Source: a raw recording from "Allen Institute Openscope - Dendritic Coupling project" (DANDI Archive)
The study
Awake head-fixed mice, free to run on a wheel, watch visual sequences whose habitual patterns are sometimes violated, while a dual-beam two-photon mesoscope records two depths of visual cortex at once. It asks whether coupling between apical dendrites and cell bodies depends on how well visual input matches predictions.

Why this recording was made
It is one of many sessions, not chosen for what it shows, and may be uneventful. Female mouse 621603 (Rbp4-Cre;Camk2a-tTA;Ai93, 168 days old), posteromedial visual area; layer 5 pyramidal neurons express GCaMP6f (brighter when calcium rises). Left: nominal depth 20 µm, aimed at apical dendrites. Right: 267 µm, aimed at cell bodies. Bright cells can ghost between panels; contrast is set separately. Clip 0 to 44.41 s, 160 frames, each averaging 3 raw frames (10.7 Hz), so faster changes are blurred. Motion-corrected and denoised by the authors; gamma 0.7; scale not recorded. Movies: 'flower' forward 0.8–9.8 s; 'worms' forward 10.8–19.8 s; 'Touch of Evil' forward then reversed 20.8–29.8 s; 'worms' reversed 30.8–39.8 s; 'Touch of Evil' reversed from 40.8 s; 1 s blanks between. Running speed is near zero throughout.

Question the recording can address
Does fluorescence change in either plane, where and when, and is any change related between planes or to the movies?

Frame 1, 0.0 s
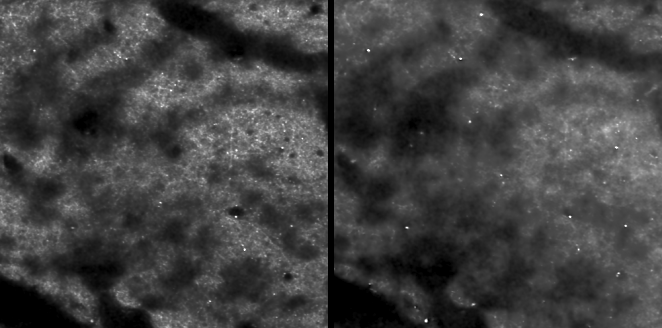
Layer 5 pyramidal neurons are the main output cells of this higher visual area. Each sends an apical dendrite up to layer 1, where its tuft receives largely feedback and associative input, while the cell body and basal dendrites sample more local and feedforward drive. In other work, tuft calcium signals can promote somatic bursts, and back-propagating spikes can light up the tuft. The experiment asks whether this link between compartments shifts when a familiar movie plays in an unexpected order, with GCaMP6f reporting calcium in each plane.

At this moment the mouse is still and the first movie has not begun. The shallow plane is a dense, fine-grained neuropil, as expected of many interwoven tuft branches, broken by dark vessels that lack indicator. The deeper panel shows the same vessels and largely the same fine grain at the same positions, too exact a match for tissue 250 µm lower. Much of its steady glow and many of its fixed bright points are therefore probably leakage from the shallow plane, so only structures unique to it can be trusted as deep. No clear field of cell bodies appears; in related work on primary visual cortex, layer 5 somata were imaged near 375 µm [PMC10192216], so this plane may cut mainly apical trunks. One frame gives a baseline and cannot show which structures are active.

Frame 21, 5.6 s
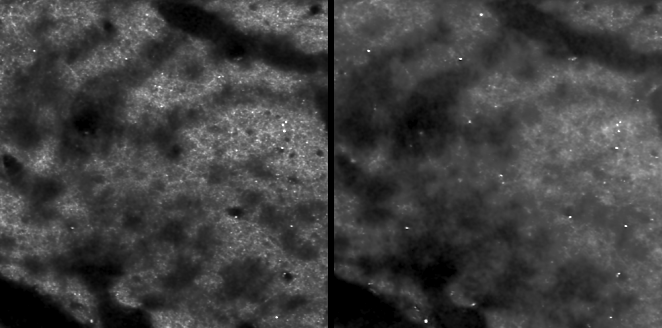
Short tuft branches fire briefly and repeatedly, while a small group of neighbouring processes enters a sustained high-calcium state. A row of short parallel segments toward the side edge, with a spot near the lower edge, lights up at 1.1–1.4 s, is nearly dark by 2.0 s, and fires again in the same places at 4.2–4.5 s. Such exact repetition suggests branches of one tuft carrying separate short bursts, or a few neurons that share drive. Elsewhere, three or four points brighten between 0.8 and 2.0 s and remain bright at 5.6 s. GCaMP6f usually decays within about a second of brief firing, so this persistence suggests repeated activity. The deep plane brightens faintly at matching positions in both cases; apical dendrites rarely run straight enough to keep an exact pattern across 250 µm, so ghosting is more likely than tuft-to-trunk coupling.

The deep plane also acts alone. Two compact structures flash at 2.5–2.8 s and a deep neurite at 4.7 s, none with a shallow match, while a few shallow segments also brighten at 4.7 s. These look like sparse calcium transients against largely unchanged neuropil. The first burst closely follows the flower movie's onset, but its repeat at 4.2 s has no stimulus change, and one presentation cannot establish a visual response.

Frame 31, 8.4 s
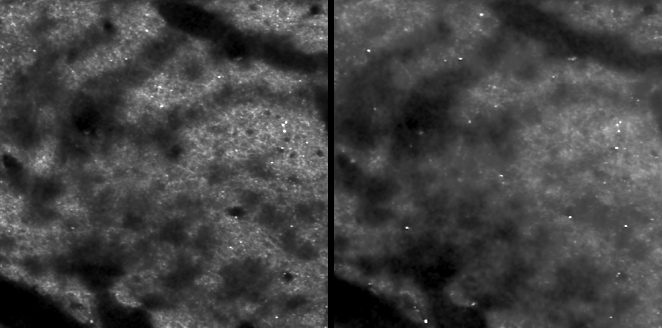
Sparse activity continues under the flower movie, with different processes active at different moments rather than the whole population rising together. In the shallow plane, a point beside the earlier cluster joins it by 6.1 s and stays bright. Two more points near the large vessel light up between 7.0 and 7.5 s, and one is still visible at 8.4 s. Such points could be short tuft segments, or separate branches crossing the focal plane.

The deep plane is now the more active one. A small, diffuse structure brightens by 6.1 s, peaks near 6.4 s and fades by 7.0 s; a compact one follows at 7.0–7.5 s, and a brighter one at the upper edge at 7.3–7.8 s. None has a shallow match, so they are probably real deep transients, and each fits a brief GCaMP6f event in a different process. Deep neurites can evidently fire while the tufts in view stay almost silent.

The three-point cluster remains bright in both panels. More than six seconds of elevation needs repeated firing if calcium explains it; neighbouring points and vessels hold steady, which makes a focus shift less likely. The staggered timing shows no clear locking to one movie event.

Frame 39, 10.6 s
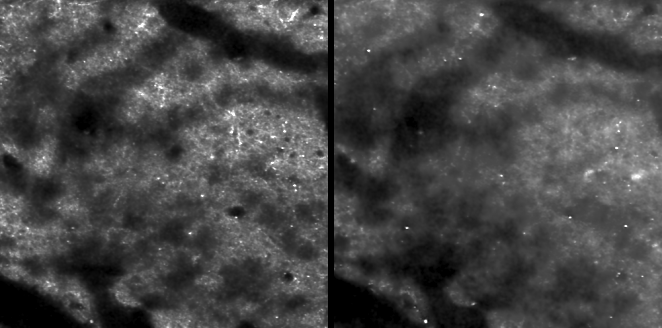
Apical tufts now show coordinated calcium events: several elongated branch segments brighten together, instead of isolated points. Deep activity comes first. Two compact deep structures flash at 8.9–9.2 s, one of them the brightest deep signal so far, with no shallow match at their own positions. Between 9.2 and 9.5 s, elongated segments near the edges of the shallow plane light up, remain bright at 9.8 s and largely fade by 10.3 s, as expected of a brief GCaMP6f transient. Shared timing among neighbouring segments suggests branches of one tuft, driven by a back-propagating burst or a dendritic spike, though several synchronous neurons could look alike. Faint deep signals at matching positions are probably ghosts.

Other tuft groups follow elsewhere: near the opposite edge from 9.8 s, along the upper edge at 10.1 s, and beside the large vessel by 10.6 s. Vessels and background stay put, so a focus shift is unlikely. Further deep structures join, a compact one at 10.3 s and two broad ones by 10.6 s, without exact shallow counterparts; these may be trunks or local dendrites, but a link to nearby tuft activity is unproven.

The first event precedes the flower movie's end and the later ones fall in the blank, before "worms", so no single stimulus change explains them all.

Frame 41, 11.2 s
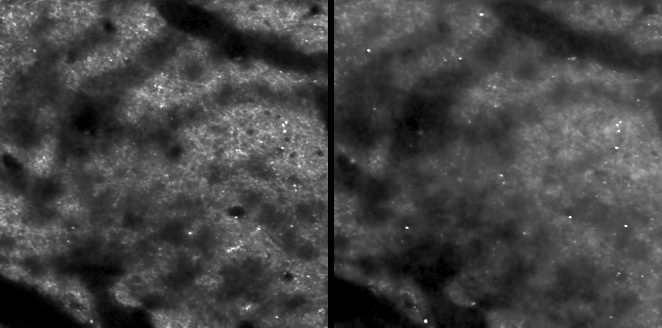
The tuft activity that began around the blank is ending, and one new branch is taking over elsewhere. The elongated segments in the neuropil beneath the large vessel and those across it are still bright at 10.9 s but mostly gone by 11.2 s. Falling back within about half a second suits GCaMP6f after a short burst, as calcium is pumped out and no new spikes follow.

The two broad deep structures do not behave as a pair. One falls to a third of its peak by 10.9 s, whereas its neighbour is as bright at 10.9 s as at 10.6 s and drops only by 11.2 s, together with the tuft segments. They are therefore probably separate processes, and the longer-lived one shares its time course with the tufts. That makes it a candidate partner, but one event cannot show that they belong to the same neuron. Neither has an exact shallow copy, which argues against simple ghosting.

A short shallow dendrite near the small round vessel is faint at 10.9 s and clear by 11.2 s, without an evident deep partner. "Worms" started at 10.8 s, so a visual response is possible, but one branch could also be spontaneously active. The three-point cluster brightens again in both planes, still favouring ghosting between them.

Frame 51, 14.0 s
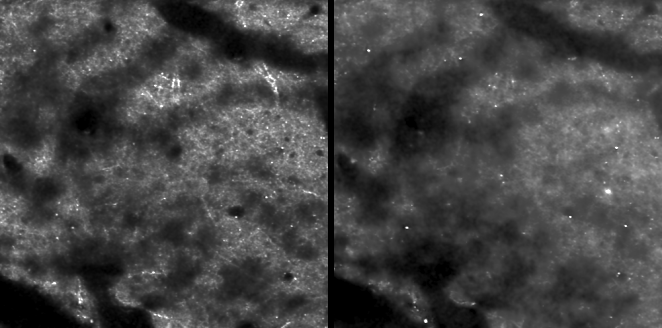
Tuft activity falls into a lull, then returns as a widespread, nearly synchronous calcium event. The branch near the small round vessel fades by 11.7 s, and the three-point cluster weakens from 12.0 s, nearly reaching background by 13.1 s. Nearby points and vessels do not change with the cluster, which favours falling calcium over a focus shift, and its parallel loss in the deep plane again fits ghosting.

One neurite at the far edge is active at 13.1 s and fades by 14.0 s. Between 13.4 and 14.0 s, separated branches light up beside the large vessel, in the neuropil below it and along the opposite vessel. They could be one broad tuft receiving a somatic burst, or several neurons firing together.

A compact deep structure brightens in the same interval without a shallow match, so it is probably real deep activity, perhaps a trunk or soma. Its timing makes it a candidate partner, but no connection is visible. Faint deep branches at tuft positions look like ghosts. "Worms" began about three seconds earlier, so this is not a simple onset response.

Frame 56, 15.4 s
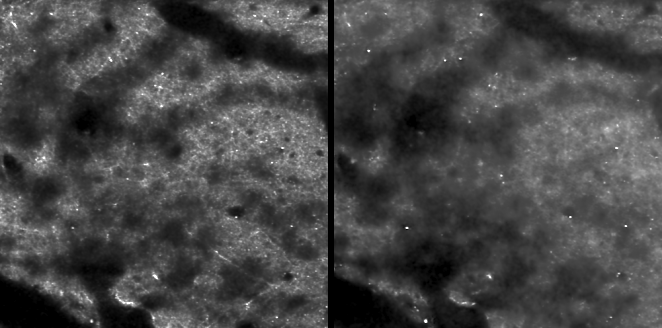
The widespread calcium event breaks up branch by branch instead of ending as a unit, and a still larger one then begins. In the neuropil below the large vessel, a pair of parallel segments drops sharply by 14.2 s, while a neighbouring oblique segment peaks then and fades by 14.5 s. Branches beside the vessel fade more slowly, mostly gone by 14.8 s. A separate dendrite farther away lights up at 14.2 s and dims by 14.8 s. This staggering weakens my suggestion of one broad tuft and favours several neurons, or branches with locally different calcium entry and clearance.

The compact deep structure stays bright at 14.2 s, falls below half by 14.5 s and is nearly gone by 14.8 s, so it still overlaps the tufts without identifying a partner.

By 15.4 s tuft branches light up again across much of the plane: a long, thin neurite, segments around the lower vessels and a group near the side edge, already over as much area as at 14.0 s. The abrupt recruitment of scattered branches suggests several neurons entering a burst within one sampling step. Matching deep signals probably reflect ghosting. "Worms" plays throughout, so no change of movie explains this sequence.

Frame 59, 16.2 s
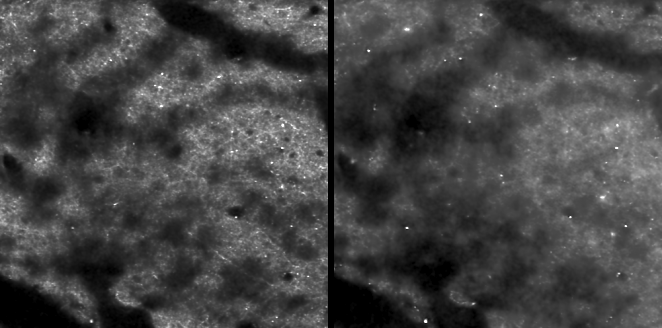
The calcium event that began at 15.4 s now recruits the widest set of tuft branches so far, about five seconds into "worms". By 15.6 s the long, thin neurite brightens along much of its length, with a beaded branch near one edge, segments between the upper vessels and a short dendrite across the field. Calcium rising along a whole process within one or two sampling steps suits an actively spreading spike, although direction is unresolved. The beaded branch has mostly faded by 15.9 s, whereas the long neurite stays bright until then and fades by 16.2 s, so the branches again recover separately.

A compact deep structure appears at 15.6 s, peaks near 15.9 s and is weak by 16.2 s. Six short tuft segments scattered around its position, none directly above it, rise and fall on the same schedule. That is what a burst from one trunk or soma into its tuft would look like, but with so many branches active a chance overlap is possible. At 16.2 s two other deep structures light up, and a few shallow spots near one of them brighten in step with it.

The spot near the lower vessel fades in both planes together, again favouring ghosting.

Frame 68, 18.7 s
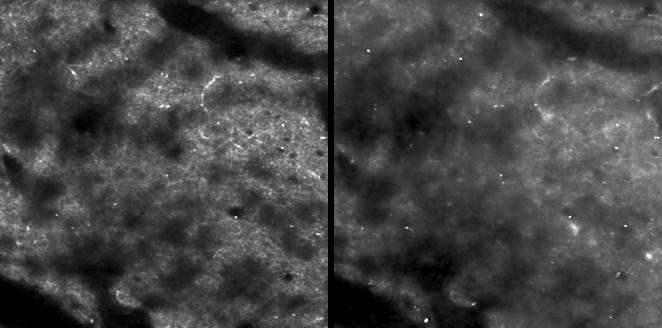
Two rounds of tuft activity pass, and in the second, deep activity precedes the shallow event. By 17.0 s a long, straight tuft branch and a beaded one across the field brighten; by 17.3 s both are fading as segments beside the large vessel light up, and these have gone by 17.9 s.

A broad deep structure then flares at 17.9 s and dims by 18.4 s, when two others appear and strengthen by 18.7 s. A curved shallow branch below the large vessel becomes bright only at 18.7 s, with other tuft segments. Its exact deep copy is probably a ghost, but the broad structure beside the branch's lower end was already active, so ghosting does not easily explain it. It could be a trunk, fork or soma of the same neuron. Back-propagation takes milliseconds, so this lag would instead suggest continued firing that recruits the tuft later, or separate neurons. "Worms" is still playing, with no stimulus switch.

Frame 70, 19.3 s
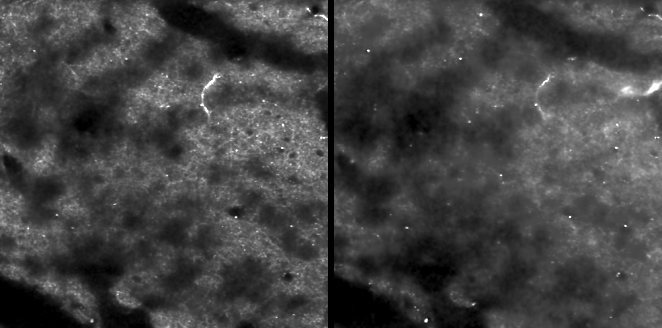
One deep process now produces the strongest calcium event so far below the tufts, probably through sustained firing. A streak beneath the large vessel, weak at 18.7 s, becomes very bright by 19.0 s. A neighbouring patch joins it, and by 19.3 s the two are linked, with a thin process tapering away. This broad, branching form suggests a thick dendrite or trunk fork, although a soma partly in focus is possible. The shallow plane carries only a faint trace at the same place, so the signal probably arises deep and leaks upward.

A tuft branch across the vessel also lights up by 19.0 s and persists, making it a candidate partner by timing alone. The curved branch brightens further and stays bright, while the broad structure at its lower end has fallen to about half by 19.3 s. Prolonged local calcium in the tuft could explain this mismatch, but so could separate neurons. Most other recently active segments and both earlier deep structures fade, all before "worms" ends.

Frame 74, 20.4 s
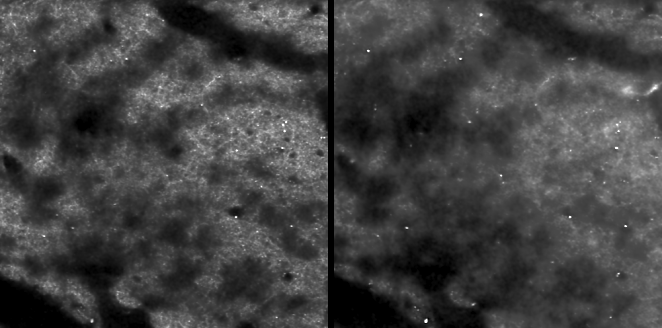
The strong calcium event winds down in both compartments, peaking and falling a little later in the deep process than in the tuft. The deep fork is brightest at 19.6 s, then declines and is still visible at 20.4 s, while its thin tapering extension is lost earlier. The streak halves in about 0.7 s and its neighbouring patch in about 0.8 s, against 0.5–0.6 s for the tuft branch across the vessel and the upper part of the curved branch. The difference is modest, and the fork's peak exceeds the display range, which lengthens its apparent decay. Thick dendrites have less membrane per volume to pump calcium out, so a slightly slower recovery would be expected; continued weak firing could do the same.

The tuft branch across the vessel is down to less than half by 19.8 s, and the curved branch is nearly gone by 20.4 s, its upper part outlasting the middle. These small offsets weaken a timing link to the fork without excluding a shared neuron. The curved branch's deep copy fades broadly in step, fitting a ghost.

The three-point cluster revives from about 19.8 s in both planes. Its renewed activity around the end of "worms" and into the blank argues against a response exclusive to the flower movie.

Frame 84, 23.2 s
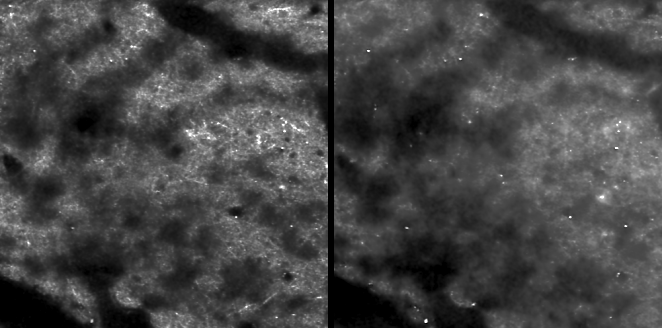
The layer 5 network passes through a quiet spell, broken by one small event shared between planes, and then a broad set of tuft branches enters a high-calcium state almost together. The deep fork keeps losing calcium and only faint traces remain by 22.6 s. At 21.2 s the compact deep structure seen at 15.6–15.9 s flashes again, and the same six short tuft segments brighten with it, at roughly two thirds of their earlier strength, then fade with it by 21.8 s. With little else active, chance overlap is far less likely: this looks like one trunk or soma bursting into its own tuft, or neurons that reliably fire together. A smaller deep structure, also active at 16.2 s, lights up alone at 21.8–22.1 s, so deep firing can also occur without a visible tuft.

From 22.9 s to 23.2 s, many segments below the large vessel, others across it and some near the lower edge become bright. Such scattered recruitment more likely reflects several neurons sharing input than one tuft. A broad deep structure appears in the same interval, at the place that fired at 16.2 s, and the shallow spots that accompanied it then brighten again. Together they form a second candidate pair; the small deep point beside it matches one of these tuft spots and is probably a ghost.

"Touch of Evil" began 2.4 s earlier, so a response to its content is possible, but not a prompt onset response.

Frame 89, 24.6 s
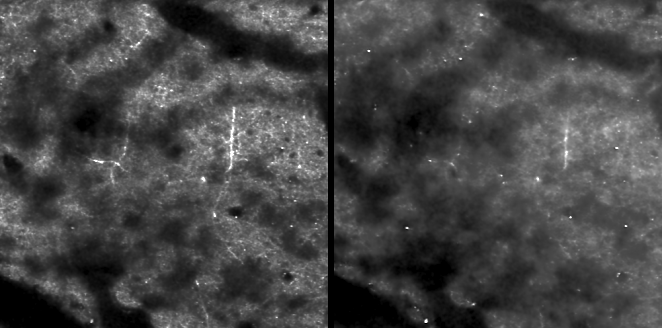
The broad tuft event subsides, and a long apical branch then fires brightly. Most scattered segments lose their signal by 24.0 s, again at different rates. The deep structure that rose with them has largely faded by 23.7 s. A diffuse deep patch nearer the large vessel and a compact deep structure peak at 23.5 s, and another deep structure flares at the upper edge at 24.0 s, all without exact shallow matches. The compact one lies right beside the structure that fired at 15.9 and 21.2 s, yet that structure's six tuft segments stay quiet, so their earlier pairing was specific rather than a general rise in the area.

The long branch is faint by 24.3 s and brilliant at 24.6 s along most of its upper length, with short side protrusions and a weaker continuation toward a small vessel. Its upper stretch is the straight branch that fired weakly at 17.0 s. Weak firing followed by a burst or dendritic spike could produce the two-step rise, since GCaMP6f responds more than proportionally to closely spaced spikes. A forked dendrite across the field brightens too, perhaps in another neuron sharing its input.

Both have fainter deep copies matching in shape, so these are probably ghosts rather than coupling. "Touch of Evil" is playing, but its reversal time is not given, so neither event can be tied to a violation.

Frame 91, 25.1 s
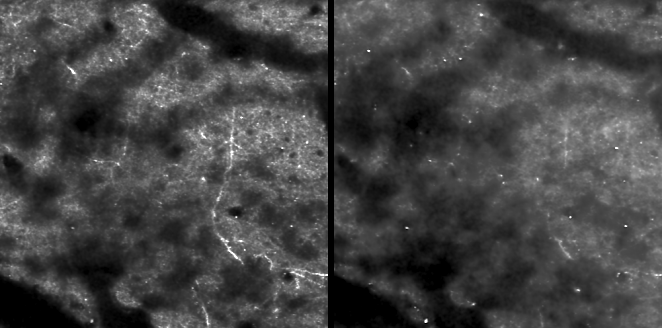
The active zone shifts along the long apical path: its upper stretch loses calcium while its lower stretch, past the small vessel, stays high. At 24.9 s the whole path is traceable, the upper part bright since 24.6 s and the lower part newly so. By 25.1 s the upper part has dimmed, but the lower segment is almost unchanged. A travelling spike would cover this path in milliseconds, so the lag suggests two dendrites that meet, or two local events. Two dendrites look more likely: the upper stretch also fired at 17.0 s without the lower one, and in primary visual cortex branches of one tuft nearly always rise together [PMC6974354].

Branches at the lower edge rise with the lower segment at 24.9 s, and branches near the side edge and a short dendrite across the field peak at 25.1 s, while the forked dendrite fades. A compact deep structure, with no shallow signal at its own place, is also bright at 24.9–25.1 s and follows the lower segment and lower-edge branches, so it is a candidate trunk for them.

The deep copies of the long path switch from upper to lower segment in step, strengthening the ghost reading. If the forward and reversed halves are equal, reversal comes near 25.3 s, after this onset.

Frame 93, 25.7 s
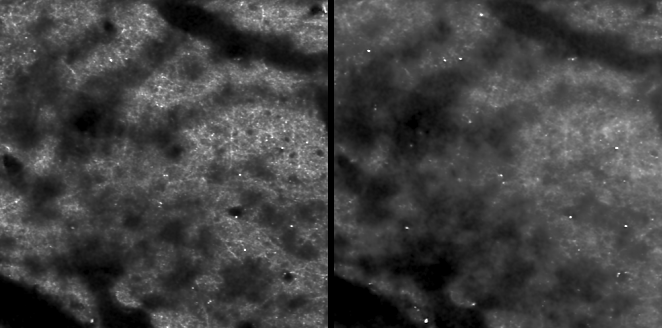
The tuft firing has stopped, and these dendrites return quickly toward resting calcium. The long apical branch loses most of its signal between 25.1 and 25.4 s. Its middle stretch is barely traceable by then, and weak remnants of the upper and lower segments persist at 25.7 s. Such a fast fall suits thin processes, whose large surface relative to volume speeds calcium extrusion, and GCaMP6f's steep response exaggerates the drop.

The branches at the side and lower edges fade alongside the lower segment, compatible with one tuft but equally with neurons losing shared drive. A short process beside that segment holds its signal until 25.4 s, then fades. Vessels and sharp points stay put, so a focus shift is unlikely.

The deep copies disappear in step, again fitting ghosts. The separate deep structure seen at 24.9–25.1 s is also nearly gone by 25.4 s, no slower than the tuft branches, so its whole time course stays compatible with a shared neuron without proving one. Two short shallow processes at the far edge brighten briefly at 25.4 s, near the estimated reversal, but no broad tuft response follows within this interval.

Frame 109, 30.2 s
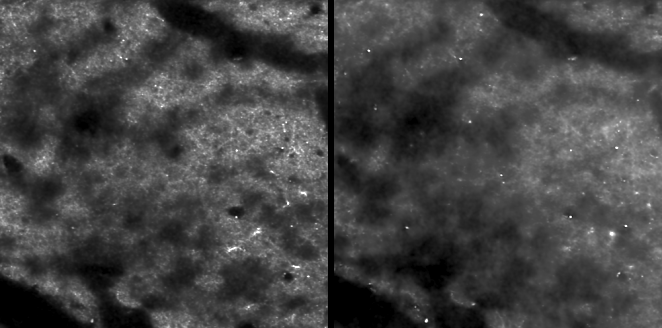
Layer 5 dendrites stay mostly quiet for about four seconds, then a scattered tuft event occurs together with activity in a deep structure. The lull has brief exceptions: a compact deep structure lights up alone around 26.8 s, and short segments below the small vessel brighten at 27.1–27.7 s and nearly fade by 27.9 s. A small group of points, probably the recurring cluster, strengthens from 27.9 s in both planes, again fitting ghosting.

By 29.9–30.2 s, stout segments on both sides of the small vessel and others farther toward the edge are brilliant. The compact deep structure beneath the middle of this group is the one that fired at 15.9 and 21.2 s, and the same six short tuft segments respond with it for the third time, now at their strongest. A weak rise in the deep structure at 28.8–29.0 s brings only about a tenth of that tuft signal; from 29.6 s both climb together, so neither plane leads within the 0.28 s sampling. This repeatable, position-specific pairing is strong evidence for coupling, most simply one neuron's trunk or soma bursting into its tuft, although closely linked neighbours cannot be excluded. Brighter branches near the small vessel that were not part of the earlier events probably include other neurons.

The presumed reversed half brings no broad response. The event peaks in the blank, so it could be a response to movie offset or spontaneous.

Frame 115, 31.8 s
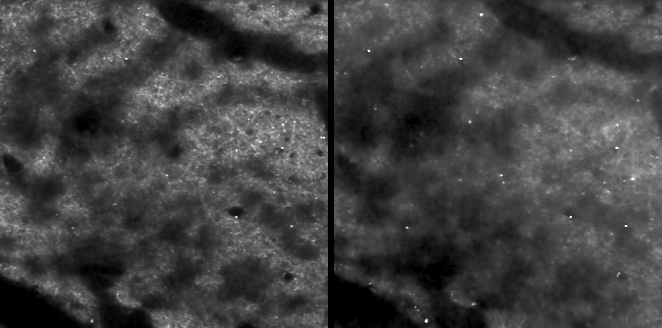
The paired tuft-and-deep event ends in both compartments together, and a new scattered round of dendritic firing follows around the start of reversed "worms". The six segments around the small vessel and the compact deep structure fall to about half by 30.4 s and to a quarter or less by 30.7 s. This shared decline adds to the case for one neuron's burst ending. A branched patch farther up peaks at 30.4 s and fades by 30.7 s, so it follows its own course.

Processes at the lower edge and a thin dendrite below the large vessel are already active at 30.7 s, peak near 31.0 s, then decline. The movie starts at 30.8 s; because each frame averages about 0.3 s, either spontaneous firing or an onset response remains possible.

The deep structure bright at 31.0 and 31.3 s is the one that fired at 14.0 s. It has no exact shallow match, but a short tuft segment toward the side edge that rose with it then rises with it again, as do weaker ones farther off, making this another repeated deep-and-tuft pairing. By 31.8 s the tufts are quiet, apart from points at the side edge, while another deep structure brightens.

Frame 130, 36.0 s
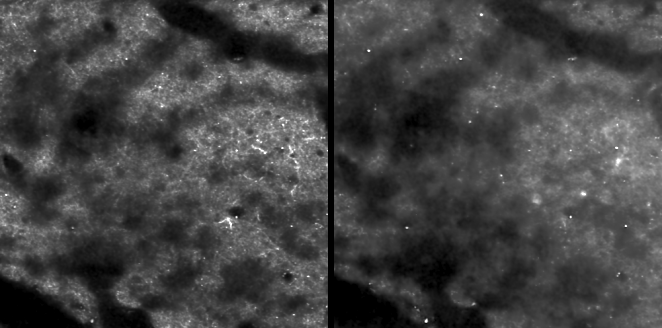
Deep processes fire one after another, two of them taking their own tuft segments along, and then many branches in both planes become active together. The structure bright at 31.8 s is gone by 32.4 s. The one active at 14.0 and 31.0 s lights up at 32.1–32.4 s, again with the tuft segment toward the side edge. At 33.2 s the structure active at 15.9, 21.2 and 30.2 s fires, and its six short tuft segments rise with it for the fourth time, at about 60% of their strength at 30.2 s; both are gone by 34.1 s. Tuft activity here is small in area, yet it is the activity expected if each deep process recruits its own sparse tuft. By contrast, the deep structure bright at 35.2 s, which also fired at 16.2 and 22.1 s, has no visible shallow partner, perhaps because its tuft lies outside the imaged plane.

By 36.0 s many branches below the large vessel and a stout forked segment beside the small vessel are brilliant. At least three other deep structures, one broad and rounded, have brightened from 35.8 s. Several active deep structures favour a group of neurons sharing drive over one cell. The elongated deep structure lies close to a bright tuft segment, so some ghosting is possible there; the compact and rounded ones have no clear shallow match. Reversed "worms" began five seconds earlier, too long for an onset response.

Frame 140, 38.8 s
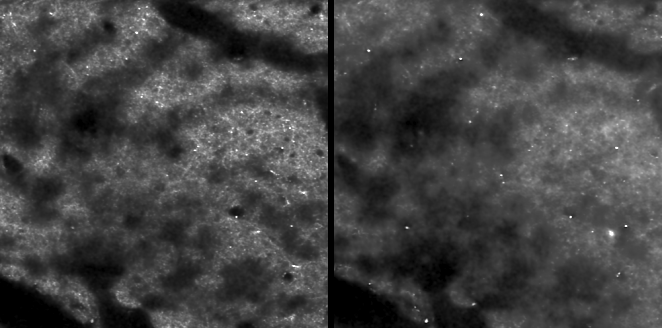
Active dendrites hand over to a new set before the network falls quiet, and then the most reliable tuft-and-deep pair fires again. By 36.6 s the forked segment and most branches bright at 36.0 s have lost calcium, while a curved branch with a long side arm lights up. It lies well below the one that curved under the large vessel near 19 s, so it is a different dendrite. It is fading by 36.9 s, though a short process at the side edge stays bright. This turnover favours different neurons firing in sequence. Most of the earlier deep structures fade too, although the rounded one lingers to about 37 s, and two others appear: one lies close to the curved branch's arm and may be partly ghosted, the other, which fired alone at 26.8 s, has no shallow match.

Both planes are nearly quiet from 37.4 to 38.3 s. At 38.5–38.8 s the compact deep structure of 15.9, 21.2, 30.2 and 33.2 s becomes brilliant, and its six short tuft segments rise within the same sampling step. A fifth joint event, with little else active, makes chance co-activity an unlikely explanation; one neuron's trunk or soma bursting into its tuft fits best. Reversed "worms" continues, so no stimulus switch triggers the event.

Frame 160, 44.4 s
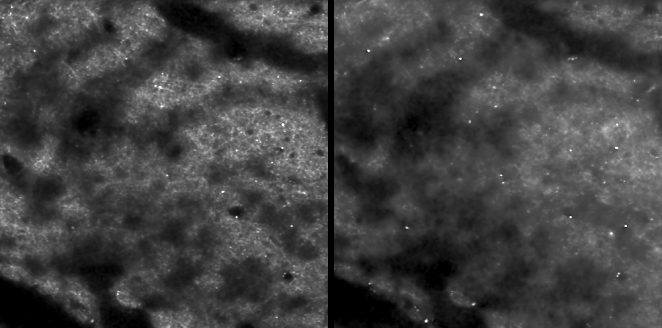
The paired deep structure and tuft fall silent together, other dendrites take turns, and the pair begins to fire again as the clip ends. Deep structure and tuft segments are both quiet by 39.7 s. At 44.1–44.4 s the structure lights up at the same place, reaching about 40% of its 38.8 s level by the last frame, and its segments rise with it, most clearly the one nearest the side edge. The weaker tuft signal largely follows the weaker deep event, and their ratio stays close to that at 21.2 s, so this sixth joint event gives no evidence that tuft invasion failed.

Between these events, tufts fire elsewhere. Bright branches at the upper edge light up at 40.2–40.8 s, mostly in the blank, and points beside the vessel at the far side edge strengthen from 40.8 to 41.6 s. At 42.2–42.5 s a long curved dendrite, a short stout process and a branch along the lower vessel light up together, and are mostly gone by 42.7 s. At 43.6 s segments near the upper edge and below the large vessel follow. Their faint deep copies look like ghosts. Separate deep structures flash without shallow partners at 41.9, 42.7 and 43.3 s.

Reversed "Touch of Evil" starts at 40.8 s, but this staggered activity shows no population-wide onset response, and a single presentation cannot reveal a violation signal.

